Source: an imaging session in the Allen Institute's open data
# Two motor cortex neurons were put in charge of reward, and neither fired more for it

Two neurons, 160 µm apart in the upper motor cortex of one mouse, were each given control of a water spout on the same afternoon. The first was lively at rest and fell almost silent once the task began, although its activity was now meant to earn the water. The second was nearly silent at rest and came alive in the task, minutes before it had any control. Giving it control added nothing measurable.

Comparing rest with the task would suggest that the second cell had been trained. The fuller record shows that it belonged to a scattered group of cells that switches on in the task and fires around licking. It also suggests why the circuit had little reason to change: for much of the session, noise in the measurement was enough to bring the water.

## The circuit and the experiment

Layer 2/3 of motor cortex combines sensory input with input from other motor areas and passes the result to the deeper output layers. A brain-computer interface tests how flexible this layer is by making reward depend on one chosen neuron. In published work with this task, mice raised the chosen neuron's activity about 2.2-fold within 40 trials, while most other cells changed little (Daie and colleagues, 2026, bioRxiv preprint).

This mouse, head-fixed and water-restricted, was an eight-month-old male of the Ai230 line, which carries the calcium indicator XCaMP-G and the light-gated channel ChRmine. The records do not say which cell types expressed them or how much training the animal had received. A two-photon microscope imaged a square about 830 µm wide, 120 µm deep in primary motor cortex, 30 times a second. Of roughly 1,200 detected cells, 621 had activity clearly above noise during the task. Population percentages below refer to those.

On each trial the spout withdrew and a tone sounded 0.4 seconds later. The spout then stepped towards the mouth when the chosen cell's brightness exceeded a threshold, faster for a brighter signal. If it arrived within ten seconds, the trial was a hit and a lick released water. Licks were recorded only when the tongue reached the spout.

After 2.5 minutes of rest, the first neuron, cell A, controlled 15 trials. The second, cell B, then controlled a main block of 120 trials lasting 23 minutes. A final 19 minutes without the task were spent delivering brief light pulses to chosen sites. A similar round of pulses had ended about six minutes before the rest period. Both cells were followed from rest onwards. A "burst" in either means that its brightness at least doubled, which probably takes several spikes.

## 1. The task silenced one cell and woke the other

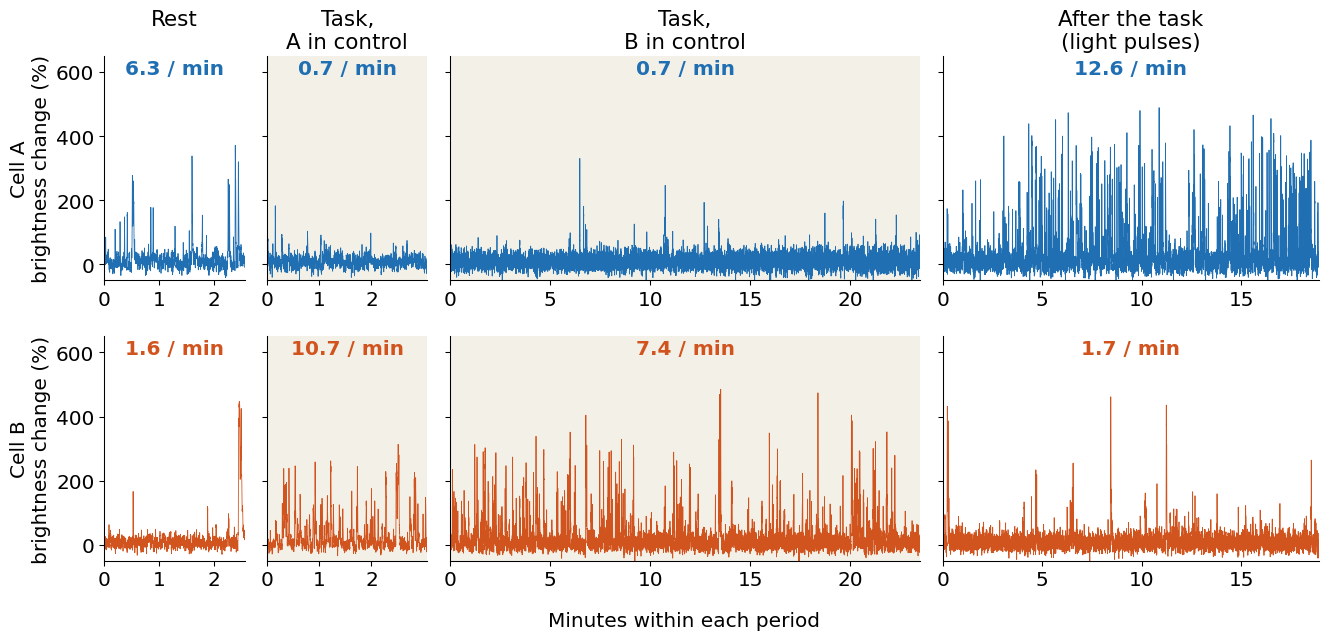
Cell A produced 6.3 bursts a minute at rest. While it controlled the spout it produced two bursts in three minutes, or 0.7 a minute, and it stayed at that rate through the main block. After the task it came back, with 3.7 bursts a minute in the first three minutes and 12.6 over the whole final period.

Cell B did the reverse. It burst 1.6 times a minute at rest, mostly in a single episode. It rose to 10.7 while cell A was in control, averaged 7.4 during its own block, and fell to 1.7 afterwards.

Cell A had not drifted out of focus, since its baseline brightness was the same at rest and in its own block. Its later bursts were not locked to the light pulses, although the stimulation may have raised excitability in general. The switch also reached beyond these two cells, which lay near opposite extremes. Among 119 cells followed through all four periods, the preference for rest or task at the start modestly predicted the same preference at the end (rank correlation 0.37).

The likely cause is a change of input that comes with working for water, exciting some cells and inhibiting others. Other work shows that layer 2/3 of motor cortex represents the same movement differently in different contexts, and that this depends on input from secondary motor cortex (Omlor and colleagues, 2019, Nature Communications). That pathway is one candidate here, and movement, arousal or posture are others. Whatever the source, activity at rest was a poor guide to what these two cells would do in the task.

## 2. Cell B belonged to a scattered ensemble that fires around licking

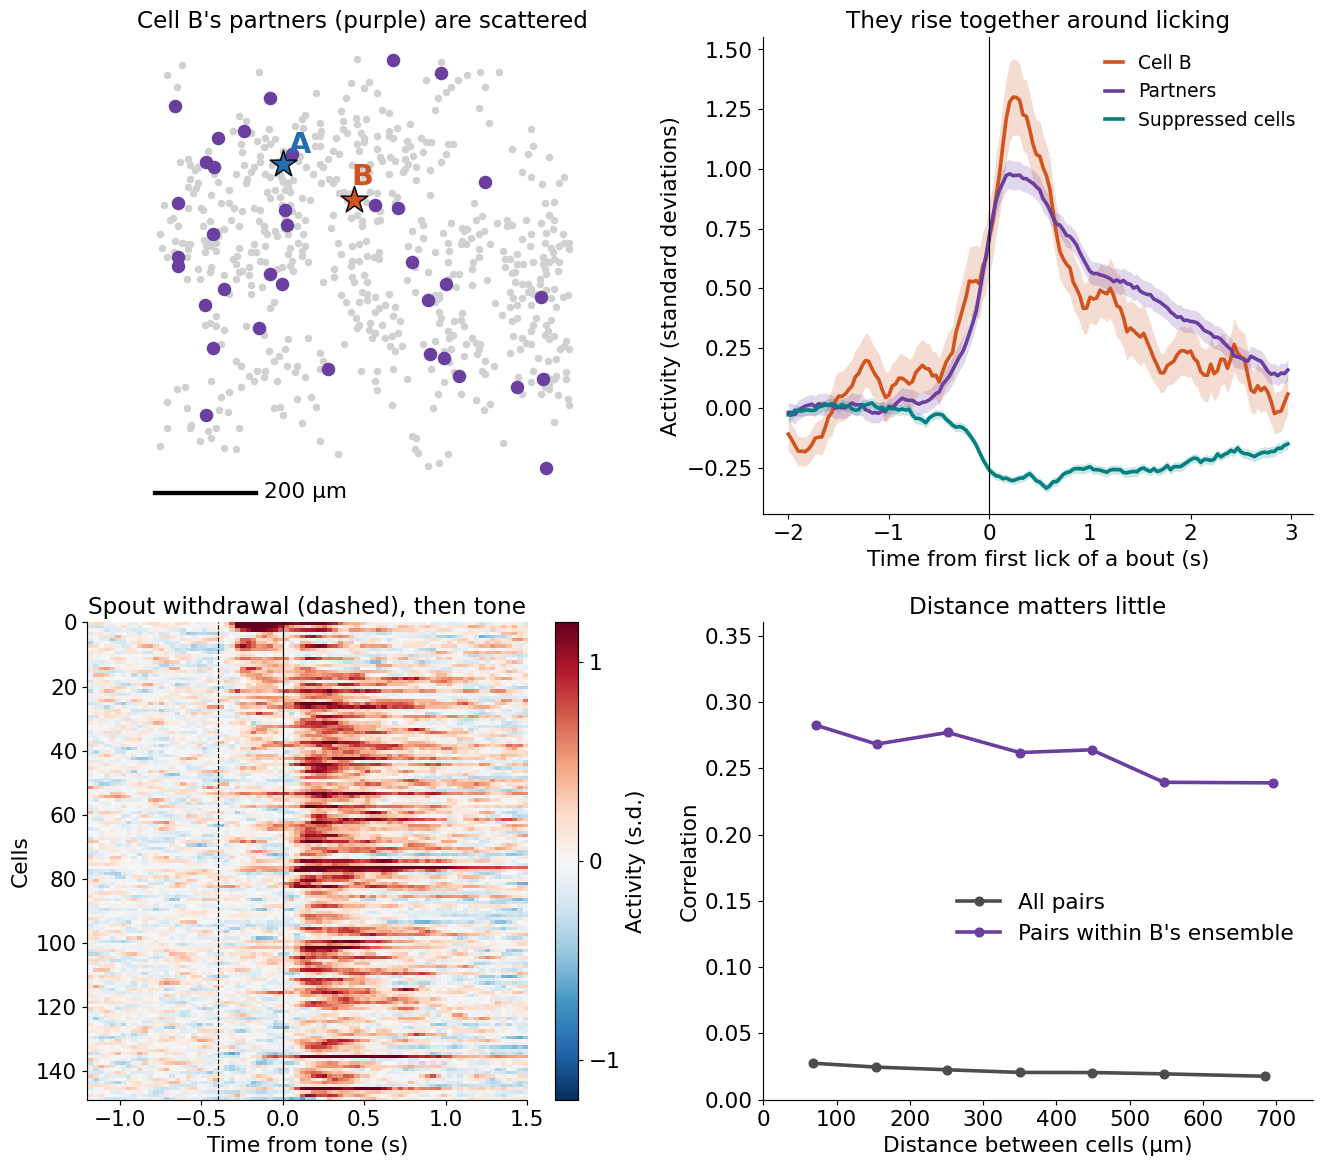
Cell B rose and fell with 36 partners, together about 6% of the active cells. The average correlation between members was 0.26, against 0.02 between cells in general. The ensemble began to rise about 0.3 seconds before the tongue first touched the spout and peaked 0.2 seconds after (upper right). It burst about 15 times a minute while the mouse was performing well and about once a minute at rest. A larger group of 97 cells, many also active with licking, fired strongly in occasional bouts at rest as well.

Of cell B's bursts, 58% fell within half a second of a lick, where chance would give 23%. The link was already present before B had control (55% against 33%). So was its set of partners: the pattern of B's correlations with the other continuously followed cells resembled the pattern in the main block (correlation 0.66).

Recorded licks were only part of the story. In held-out stretches of the recording, licks, tones and rewards predicted 15% of B's fluctuations. Adding brain motion, a rough sign of body movement, raised this to 27%. Other neurons more than 50 µm away predicted 53%. With those behavioural measures and the shared background glow accounted for, B's correlation with its partners' average fell only from 0.59 to 0.47.

The partners were no nearer to B than other cells were, at a median of about 300 µm (upper left). Members 700 µm apart were almost as well correlated as members less than 100 µm apart, at 0.24 against 0.28 (lower right). Across all pairs, correlation fell gently from 0.028 to 0.018 over that range. Of the five largest co-active groups, only one was spatially clustered, a set of 11 mostly tone-responsive cells.

Such a wide spread suggests a shared input or long horizontal connections. Nearly half of the ensemble's bursts came more than a second from any recorded lick. About 60% of those coincided with a small shift of the brain, against about 20% by chance, although the bursts were too large to be an artefact of such shifts. The ensemble may follow licks that fell short, or a movement that accompanies licking, such as bracing the forelimbs. No video was available to test these guesses.

## 3. The mouse could win without either cell bursting

The mouse succeeded on 14 of cell A's 15 trials. On 13 of those 14, cell A produced no burst while the spout was travelling. A more lenient definition of a burst still leaves nine.

The signal from a single cell is noisy from frame to frame, and the threshold sat close to the baseline. Between bursts, both cells crossed it on about a quarter of frames, and those crossings moved the spout. Quiet stretches supplied 88% of the spout's steps under cell A and 62% under cell B.

Cell B's bursts did have an effect, tripling the spout's pace from 1.3 to 4.0 steps a second. But they were often unnecessary. A simple model of the spout, fitted to these trials and reproducing 117 of the 120 outcomes, estimates what burst-free signal alone would have earned. It would have won essentially all of cell A's trials and all of cell B's first 23. Over the main block it would have won about half, compared with the real 79%.

Quiet stretches may hide single spikes, so they cannot be called wholly free of neural signal. Even so, early bursts changed only how soon the water came. If learning depends on outcomes being better than expected, these cells received a weak teaching signal.

## 4. Control did not strengthen cell B

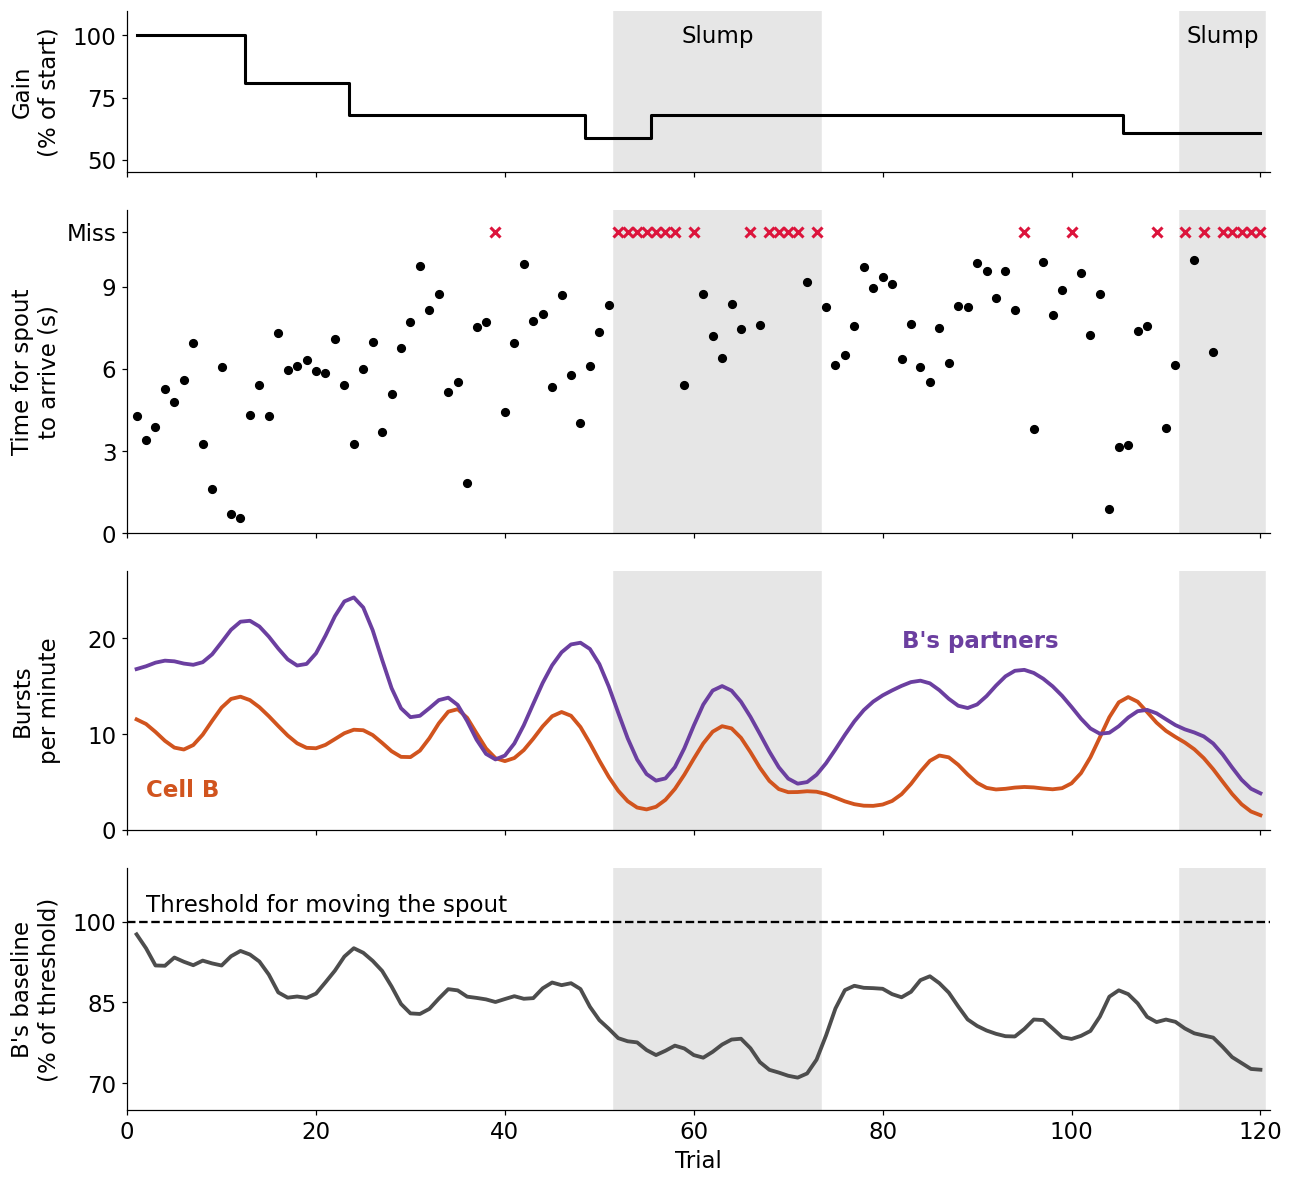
Cell B burst 10.7 times a minute in the three minutes before it had control, and 10.4 times a minute in its first three minutes with control.

The task was then made harder by lowering the gain, the spout speed produced by a given brightness (top row). The gain fell to 81% of its starting value at trial 13 and to 68% at trial 24. Cell B did not compensate. Across the three settings it burst 10.9, 9.9 and 10.0 times a minute, and the spout's median travel time lengthened from 4.1 to 5.9 to 6.9 seconds. After trial 51 the cell averaged only about six bursts a minute. Burst size stayed much the same throughout.

Its bursts tended to come late in the trial. They began 5.8 times a minute while they could still move the spout, and 12.5 times a minute once it had arrived and the mouse was collecting its water. Late bursts could still help. On two thirds of hits the mouse was already licking as the spout drew near, and on nearly half a burst began in the last second of travel.

One measure hints at learning. Over the first 40 trials, B's activity in the second before reward grew more steeply than that of 92% of cells, as in the published sessions. That trend was indistinguishable from chance (p = 0.64), however, and over the whole block B ranked near the middle. B may also have been chosen because it was lively in the first block, which could mask a small gain.

The simplest account is that B kept following its ensemble, and that this brought enough water. One easy session says little about what the cell could have learned under stricter conditions.

## 5. In slumps the ensemble faded while the tone response held

Misses came in runs. In trials 52–73 and 112–120, shaded in the figure, the mouse won 10 of 31. Elsewhere it won 85 of 89. During these slumps the bursts of B's partners halved, from 15.1 to 7.7 a minute. The cells that respond to the tone were undiminished, and their response did not predict hit or miss. The cortex still registered the start of each trial.

Mice are known to drift between engaged and disengaged states lasting minutes (Hulsey and colleagues, 2024, Cell Reports), but the ensemble's decline need not reflect such a state. It was confined to misses, when the spout never arrived and there was little to lick. On the slumps' ten hits the partners burst about 13 times a minute, much as on other late hits, against about six on the misses. They were only marginally quieter in the first four seconds of a miss, ahead of any recorded lick (p about 0.05), so cause and effect are tangled.

The apparatus contributed too. Each slump began within six trials of a further cut in gain. Readings also sank through the block by about a tenth of B's baseline, even in the darkest parts of the image, which points to drift in the detector rather than fading cells. The first slump began just after a sudden shift of the brain, and during it B's baseline was 15% below its earlier level (bottom row). That left noise less able to reach the threshold. The success expected from burst-free signal fell from about 80% to under 10%.

Around trial 75 many cells abruptly brightened or dimmed, probably because the focal plane shifted, and B became about 15% brighter. The mouse won 35 of the 38 trials from 74 to 111, although B's burst rate had barely changed (6.2 a minute against 5.3). The partners did regain much of their activity, but the recovery in hits was probably largely optical.

A plausible sequence is a feedback loop. A weaker reading brings the spout more slowly, the mouse licks less, the ensemble goes quiet, and B's remaining drive goes with it.

## 6. The surrounding cells kept their preferences

The rest of the population behaved much as expected of motor cortex. The spout's withdrawal excited 6% of cells. The tone excited 20% and suppressed 3%, with the rise starting within about a tenth of a second (lower left of the second figure). The start of a lick bout excited 35% and suppressed 9%. Chance would give about 0.5% in each direction. Counting every detected cell, however faint, the tone excited 15% and licking 26%.

When licking stopped, 26% of the active cells declined and only 4% rose. Most of those that rose had been suppressed during licking or reward and were simply returning to their usual level.

These preferences held. Response strengths across cells correlated at 0.63 between the two halves of the block for the tone, and at 0.79 for licking. Alternate trials, which show the limit set by noise, gave 0.71 and 0.87. Of the cells clearly modulated in the first half, 95% or more kept the same sign in the second.

The tone response did not fade over 120 repetitions. The tone often jolted the brain slightly, so part of the response may reflect a startle movement. It was no smaller on trials without a detectable jolt, and the surrounding tissue carried less than a fifth of the signal.

## 7. A rare episode recruited cell B into a different group

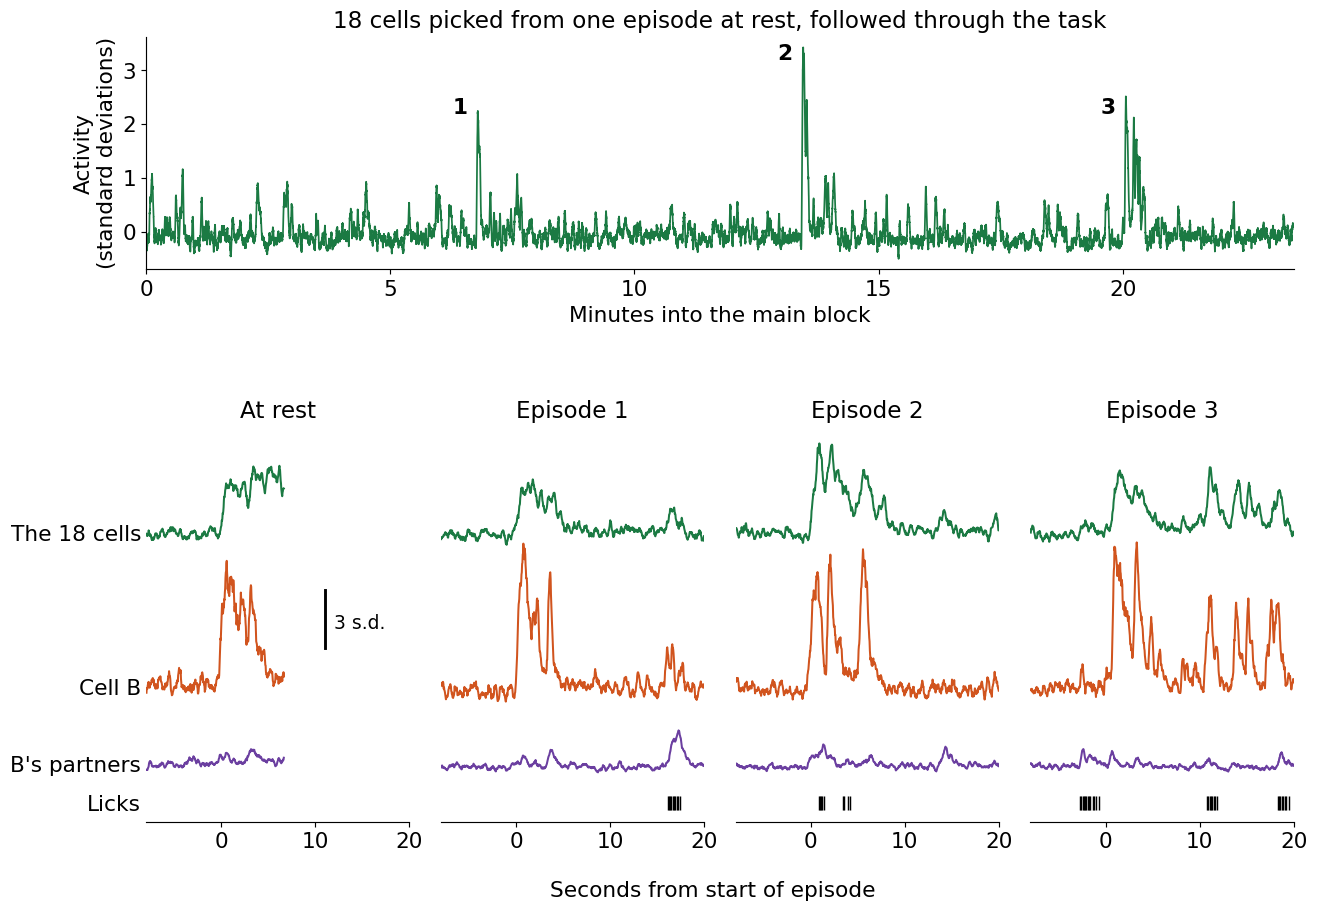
Near the end of the rest period, cell B fired intensely for several seconds, together with a distinct set of cells. Eighteen of them, picked from that episode alone, had their three largest activations of the main block at 6.8, 13.4 and 20.0 minutes. Cell B fired intensely each time. These were three of its four strongest sustained discharges in the block.

The episodes had their own signature. Their patterns across the population correlated with one another at 0.63 to 0.67, and with the episode at rest at about 0.5. They matched the ten other largest population events at only 0.27. The 18 cells rose by about 2 standard deviations of their own activity, against 0.4 in those other events.

B's usual partners did not keep pace. Averaged over the first five seconds, B rose by about 3 standard deviations and the partners by 0.4 or less. Over five seconds around an ordinary lick bout, both rose by about 0.35. Cell B therefore probably has a second source of drive that its partners largely lack.

The episodes seem to have had little to do with wanting water. In two of the three B brought the spout in almost at once, and the mouse left it untouched for 15 and 9 seconds. These were the longest waits of the block, in which the median was 0.16 seconds. Each episode also shifted the brain sideways by about 3 µm, a displacement in that direction seen only once otherwise, just before the first slump.

The episodes may have left a trace. For the next minute, the 18 cells answered the tone three to four times as strongly as usual, while other tone-responsive cells were unchanged. This followed all three episodes, but it rests on only 14 tones (p about 0.02) and weakens with some other choices of time window.

My guess is a large, stereotyped body movement, such as grooming or a shift of posture. The new posture might then linger and change which cells a small startle engages. The three episodes were curiously evenly spaced, 400 and 396 seconds apart. Two intervals cannot establish a rhythm, and the episode at rest does not fit the same beat.

## What the session suggests

In this one mouse, the two chosen neurons followed the state of the animal and the groups they already belonged to. Their link to reward made no detectable difference, although the first held it for only 15 trials. That cell fell quiet in the task that was meant to train it. The other was shared between a licking ensemble and a rare event that may have been a whole-body movement.

The session does not contradict reports that single neurons can be trained within minutes. It suggests, without testing, two conditions for that learning: the cell must be active in the state the task creates, and reward must depend on its activity more than it did here.

